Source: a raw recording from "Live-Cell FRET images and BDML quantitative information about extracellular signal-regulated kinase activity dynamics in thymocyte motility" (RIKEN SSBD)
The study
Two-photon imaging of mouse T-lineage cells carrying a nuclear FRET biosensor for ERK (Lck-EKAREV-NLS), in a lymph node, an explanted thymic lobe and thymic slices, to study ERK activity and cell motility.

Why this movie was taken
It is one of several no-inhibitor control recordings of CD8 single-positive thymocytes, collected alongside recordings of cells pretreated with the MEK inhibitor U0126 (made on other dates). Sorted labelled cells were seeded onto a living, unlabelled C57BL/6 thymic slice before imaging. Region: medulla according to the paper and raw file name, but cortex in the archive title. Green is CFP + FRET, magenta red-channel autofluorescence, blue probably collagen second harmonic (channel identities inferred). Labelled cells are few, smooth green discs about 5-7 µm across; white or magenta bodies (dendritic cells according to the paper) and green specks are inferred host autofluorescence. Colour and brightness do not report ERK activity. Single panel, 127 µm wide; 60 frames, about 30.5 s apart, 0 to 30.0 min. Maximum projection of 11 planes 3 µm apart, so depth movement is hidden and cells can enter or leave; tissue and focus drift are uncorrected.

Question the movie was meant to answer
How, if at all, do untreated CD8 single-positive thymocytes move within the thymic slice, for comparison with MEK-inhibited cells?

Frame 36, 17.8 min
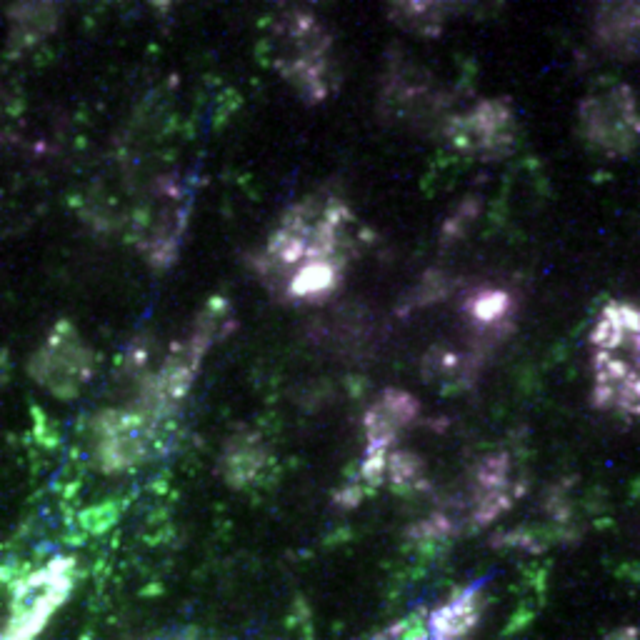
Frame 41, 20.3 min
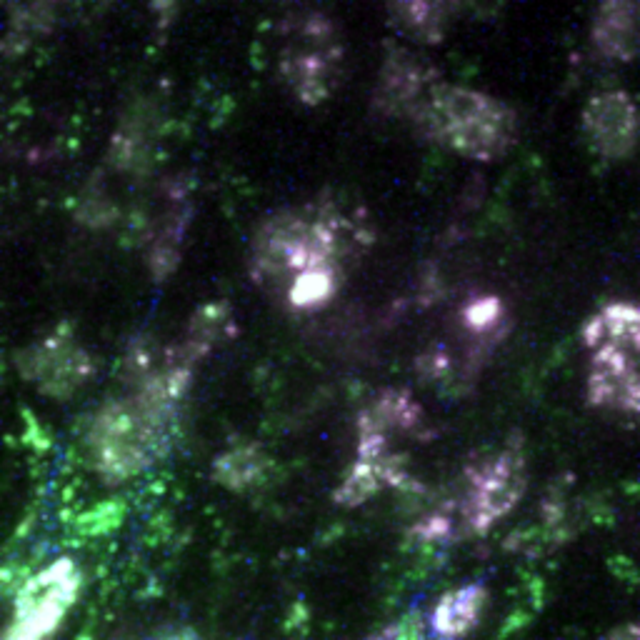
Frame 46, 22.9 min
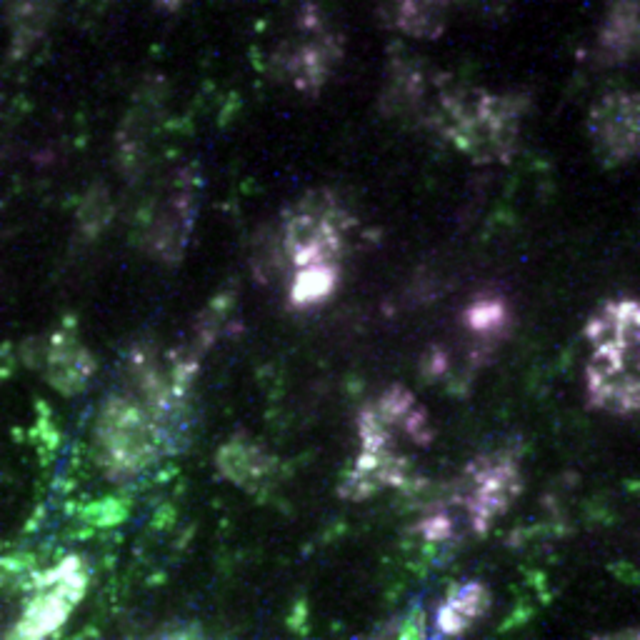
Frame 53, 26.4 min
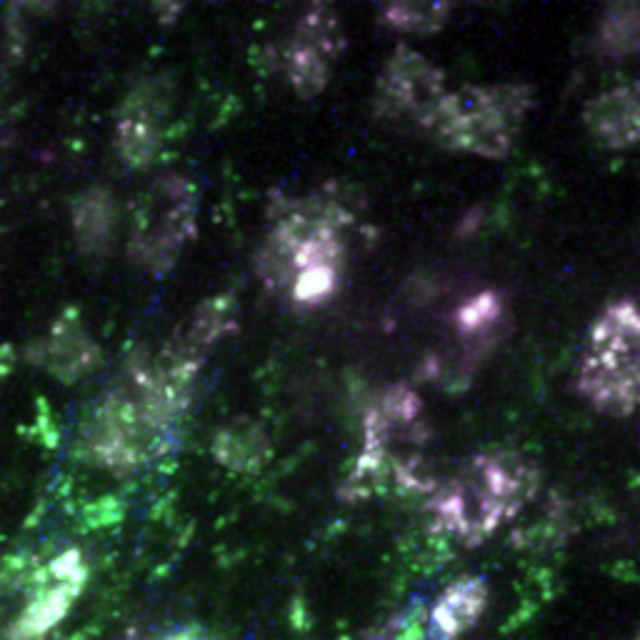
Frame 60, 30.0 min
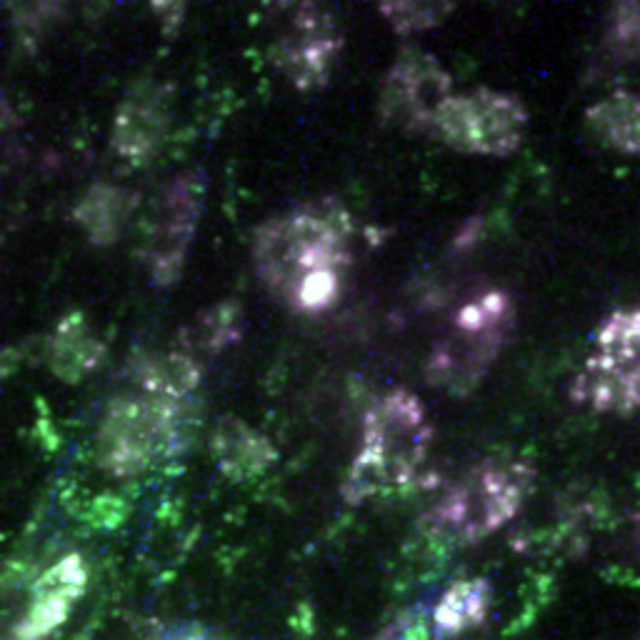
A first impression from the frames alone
Probable donor thymocyte crosses an apparently empty gap at about 15 µm per minute and is lost within about a minute. Seen: a smooth body with signal only in the biosensor channels is elongated at 23.9 min, rounder and fainter about 9 µm away at 24.4 min, and a weaker remnant lies farther on at 24.9 min (positions from the earlier notes), while host cells stay put. Known: medullary thymocytes can move at around 10 µm per minute. Inference: it is the only convincing migration in 30 min. Its dimness and two to three frames of visibility mean that 30 s sampling with minimum track-length filters would drop the fastest cells and bias control speeds downward. The early elongation may be nuclear squeezing or blur from movement during the stack.

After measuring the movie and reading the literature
One donor cell probably crosses the thymic slice
In an untreated thymus slice, one faint labelled cell probably moves about 15 micrometres in one minute and then fades, an ordinary speed for such cells; one event cannot show that the study's speed averages are skewed.

What cannot be tested comes first. The movie is a maximum projection with the biosensor channels merged, so depth, donor identity and same-cell identity are inferences. A frame-shuffle test, run after the first draft, was not decisive: my detector's one link in this movie arises by chance in 12 percent of trials, and its links in the inhibitor movies and 0525_2 are no more frequent than chance. I no longer use detector links as evidence.

What is seen is one event. A green-only elongated body lies beside the collagen-associated host cell in frame 48, a rounder one lies 9 um away in frame 49, and a weak crescent lies about 6 um farther on in frame 50. The steps would be about 17.6 and 11.6 um/min. Red is 4-6 percent of green, against about 62 percent in host specks, and drift is at most 0.25 um, so host granules or tissue movement are unlikely. Frames 49 and 48 give the two largest green-only excesses in the window, but simple traces at both sites also rise in other frames when red is not excluded. The third position is weak: it barely exceeds other frames at the same site (26.7 against 23.4), and traces at two guessed sites were negative.

I infer one moving donor thymocyte from frame 48 to 49, about 80 percent, and the same cell in frame 50, about 65 percent. The main rival, separate cells appearing at different depths, could be made by the projection itself. Why the body fades and why it is first elongated are untested. It also cannot be called the only migration in the movie: the detector recovered 49 of 80 injected blobs at amplitude 50, but 7 of 80 at 25.

The claim that 30 s sampling and track-length filters lower control speeds is not shown. One cell cannot shift a mean, and the filter is assumed. By eye, an inhibitor-treated body moving about 24 um/min is followed at 33 s intervals over frames 35-37 and faintly to 39, so that interval does not by itself prevent following a fast cell; this is also one case. Fast movement was seen by eye in one of five other movies, and in neither of the other two usable controls, which were viewed only in part.

The nearest paper is the source, PMC6277225, which plots CD8 speeds from 17 control and 18 inhibitor tracks. A review gives 12-16 um/min after positive selection, and celltrackR already treats the limited imaging window as an artefact. Nothing biological is left as new.

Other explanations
1) Two or three donor cells appearing in turn at different depths: about 14 percent. The maximum projection and 30 s gaps could produce exactly this. Against: few such detections (3 in 60 frames). But the detector recovers only 7 of 80 injected blobs at amplitude 25 and 49 of 80 at 50, so rarity is overstated for dim cells.
2) Host autofluorescence or drift: under 4 percent. Against: red 4-6 percent of green; drift at most 0.25 um.
3) Scan or display artefact: under 2 percent for f48-49; about 20 percent for f50.
4) Speed bias from 30 s sampling and minimum track length: not shown, about 10 percent as a material effect. For: this one cell would fail a filter of four or more frames. Against: in MEKi_CD8_2, at 33 s, a body moving about 24 um/min is followed by eye over f35-37 and faintly to f39. The 17 MEKi detector links show no relation of duration to speed (Spearman -0.09, p 0.74), but as they are at chance level this neither supports nor refutes the bias. No authors' track list and no filter was found in the passages read.

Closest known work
PMC6277225 (opened in passages), nearest: same dataset, plots CD8-SP speeds and reports faster motility with U0126; does not describe this cell or a detection bias.
PMC4528182 (opened at the speed passage): 12-16 um/min after positive selection; similar speed, in a review of other preparations.
PMC6525199 (opened in passages): CD8-SP on thymic slices every 15 s through 40 um; velocities plotted, no number read.
PMC10079262 celltrackR (opened in passages): limited imaging window is an artefact at long timescales, with tools for short tracks; the general form of the bias argument.
Left as new: nothing biological; only that this movie holds one short probable crossing.

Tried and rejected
Detector links as evidence of migration or repetition: rejected after frame shuffling. Duration against speed on those links: uninformative. Claim that this is the only migration in 30 min: dropped, because dim blobs are mostly missed. Fixed-disc traces at guessed f50 positions: negative, smear later located by window search. First loose detector: 138 candidates, too permissive. Misplaced frame 1 reference patch: not used. f48 axis from several components: replaced. Candidates in 0529_3 near (145,420): host granules by eye. 0522: noise. First script gave no output.

